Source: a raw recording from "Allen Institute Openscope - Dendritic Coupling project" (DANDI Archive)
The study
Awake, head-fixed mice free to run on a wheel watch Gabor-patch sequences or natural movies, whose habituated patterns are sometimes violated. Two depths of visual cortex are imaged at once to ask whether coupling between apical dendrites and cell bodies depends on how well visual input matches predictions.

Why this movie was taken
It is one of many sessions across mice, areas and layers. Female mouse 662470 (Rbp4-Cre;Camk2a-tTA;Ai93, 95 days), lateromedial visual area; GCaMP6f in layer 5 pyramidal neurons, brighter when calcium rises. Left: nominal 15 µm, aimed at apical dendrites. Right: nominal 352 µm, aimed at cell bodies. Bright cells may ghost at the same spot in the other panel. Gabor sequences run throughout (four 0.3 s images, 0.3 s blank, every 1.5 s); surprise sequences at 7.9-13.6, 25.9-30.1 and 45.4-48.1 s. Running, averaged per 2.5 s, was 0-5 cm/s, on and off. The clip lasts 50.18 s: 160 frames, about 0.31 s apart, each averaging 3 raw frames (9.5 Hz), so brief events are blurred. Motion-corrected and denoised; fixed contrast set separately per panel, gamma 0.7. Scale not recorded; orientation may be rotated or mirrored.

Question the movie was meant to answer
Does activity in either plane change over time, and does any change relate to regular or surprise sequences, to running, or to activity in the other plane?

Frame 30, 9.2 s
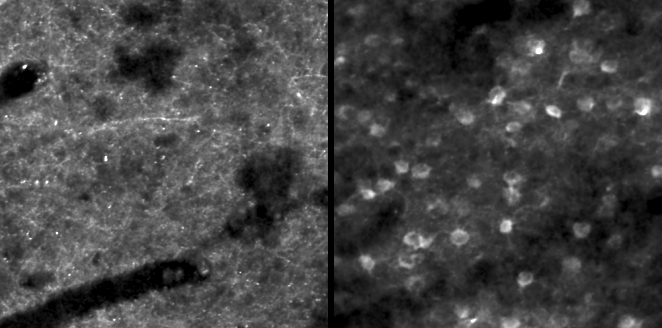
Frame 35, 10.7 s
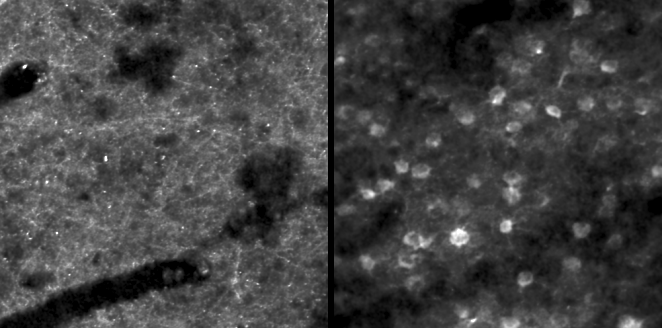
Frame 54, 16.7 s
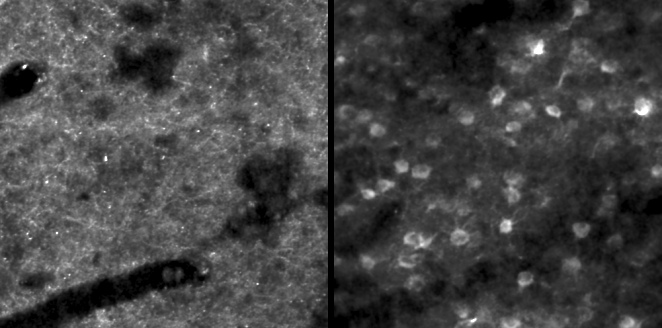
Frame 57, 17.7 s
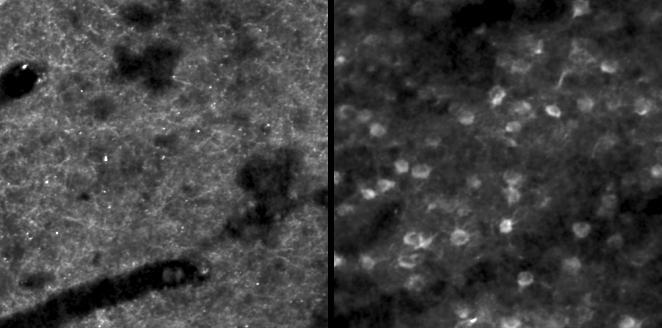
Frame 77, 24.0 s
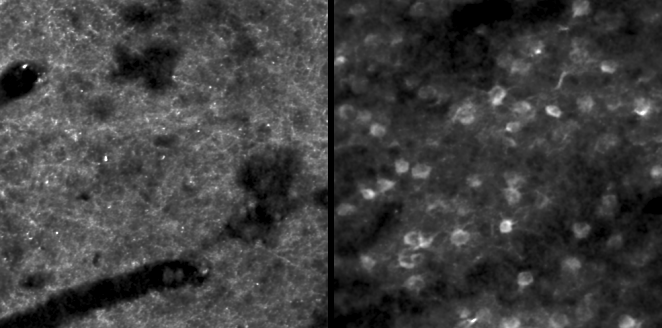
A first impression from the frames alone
One dendritic set fires once per surprise block, each time peaking near 1 s into a sequence but starting earlier. Seen: the set peaks around 8.8, 30.0 and 46.4 s and in no regular sequence of this clip. Calculated sequence phases of the peaks are about 0.9, 1.1 and 1.0 s, a narrow late band. Yet its rise is already visible at 8.5, 29.0 and 46.1 s, about 0.6, 0.1 and 0.7 s into the sequence. Inference: if the violation is carried by the last image, as in related published designs, these rises begin too early to be caused by that image in the same sequence. Late-phase tuning, running or general arousal then become more likely than a mismatch response. Three events picked out afterwards, two during fast running, and firing of the same set in an ordinary movie on a later day, all limit the claim.

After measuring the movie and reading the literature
A dendrite fired in each surprise block
One set of dendrites, probably from a single nerve cell, lit up three times in 50 seconds, once in each of three blocks of pattern-breaking images, but it was the only one of 133 active units to do so, about what luck can give, and three days later it also fired during an ordinary film.

What decides the question cannot be tested here: the whole session, its stimulus table, pupil, and raw frames. Within this 50 s clip, one unit of 133 fired only in surprise blocks, in 3 of 3 blocks.

A layer 5 pyramidal cell sends its apical dendrites to the surface of cortex, and a strong event can light up much of that tuft at once. A row of spots and short segments in the superficial panel lit up three times with branching processes in the deep panel. Peaks came at 8.8, 30.0 and 46.4 s; the set's signal outside them stayed at or below 0.18 dF/F against peaks of 0.67-1.02. That part of the finding is seen and confirmed. That the set is one cell is inferred.

The link to surprise is weak. Taken alone, 3 of 9 surprise against 0 of 24 regular sequences gives p=0.015. But the set was picked from 133 units. Shifting the block times yields an equal unit in 15% of shifts, from 34% at loose to 5% at strict thresholds; shuffling within running-speed strata gives 23%. The strict values count against me. All events of all units showed no preference for surprise (26% in 25% of the time), and activity rose about fivefold with running. The set fired in bins averaging 3-5 cm/s, yet was silent in about 15 regular sequences at such speeds. Three days later it fired during a forward natural movie in a bin averaging 0 cm/s, so neither surprise nor running is required. None of three other Gabor movies had a qualifying unit.

The first reader argued that the rises start before the last image. First raised frames are indeed early (8.52, 29.04, 46.08 s), and two fitted onsets precede the fourth image by about 0.01-0.15 s. But three-frame averaging, rounded times and unnamed denoising cover most of that lead, and similar early rises are common among 172 events of all units. The middle event has two steps, and the second follows the fourth image. So timing argues only mildly against mismatch.

I conclude: a sparse tuft event, matched to the blocks mostly by coincidence, selection and running, perhaps with sequence tuning (73%); a mismatch response 14%. Cause is untested. The excerpt is 1.3% of the session and could have produced the match.

No paper for this dandiset was found. Nearest opened is PMC10860604, which already reports violation-sensitive layer 5 dendrites in V1; PMC6974354 reports widespread tuft events raised by running. What is new is one LM case only.

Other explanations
Exclusive alternatives to the best reading (73%):

(a) Mismatch response to the fourth image: about 14%. For: 3 of 3 blocks, peaks during image 4, second step at 29.98 s after the image due at 29.8 s, strict-threshold chance of 5-6%. Against: first raised frames precede image 4 in events 1 and 3, each in the first surprise sequence of its block; first step of event 2 precedes it by 0.8 s (or is late, about 0.4 s after the end of the previous violation); firing in a forward movie.

(b) Violation carried by an earlier image in this 'fixed' block: about 8%. No methods paper found.

(c) Anticipation or block-state coding before the first violation: about 3%; needs an advance cue.

(d) Imaging artefact making the events: under 2%; drift, duplicates and same-spot crosstalk were checked.

Contributors within the 73%, not separable here: running or arousal (does not explain silence in about 15 regular running sequences), and late-phase or orientation tuning. For late-phase tuning: 4 of 22 units have all peak phases within 0.2 s, against about 1 expected for three random phases (a rough rate, since units may have more events). Against: population phase preference is not significant (P 0.12; regular sequences only, P 0.25). In the related V1 design mean orientation is random by sequence; the orientations here are unknown.

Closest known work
Nearest opened: PMC10860604 (passages). Same: A-B-C-D-G Gabor sequences with violating fourth image U, layer 5 apical dendrites, many units differing between matching and violating sequences; the Figure 8 caption is titled 'Absence of behavioral responses to pattern-violating stimuli'. Differs: V1, whole sessions, one plane per mouse, responses averaged over D/U + G. The passages read do not show single-event onsets before U. Left as new: only this one set in LM with linked deep processes, three events.

PMC10192216 (opened passages). Same: mean orientation random per sequence, violations at the end of blocks. Differs: V1 data descriptor.

PMC6974354 (opened passages). Same: layer 5 tuft events widespread and highly correlated, raised by running, about 3% branch-specific. Differs: V1, gratings or darkness, no surprise.

Abstract only: PMC10632662 (flow-perturbation responses can be larger during running; visual flow), PMC11281783 (cholinergic running-state signal and layer 5 responsiveness), PMC9981605 (unexpected grating orientation, V1).

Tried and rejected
Drift, duplicated frames, saturation: none of consequence. No projection was made. Excerpting could have produced the 3 of 3 match: 480 of 37408 raw frames (1.3%) were seen. Averaging three raw frames, plus the authors' unnamed denoising, could have produced the apparent early onset but not the events. Polygonal soma as the set's own cell body: unlikely. Population preference for surprise: none. Population phase preference: not significant. Screen in three other Gabor movies: none qualified; it did recover this set in the main movie, its positive control. Two scripts failed and were rerun (10, 15 failed; 14, 17 succeeded). Search for the denoising method: nothing useful.

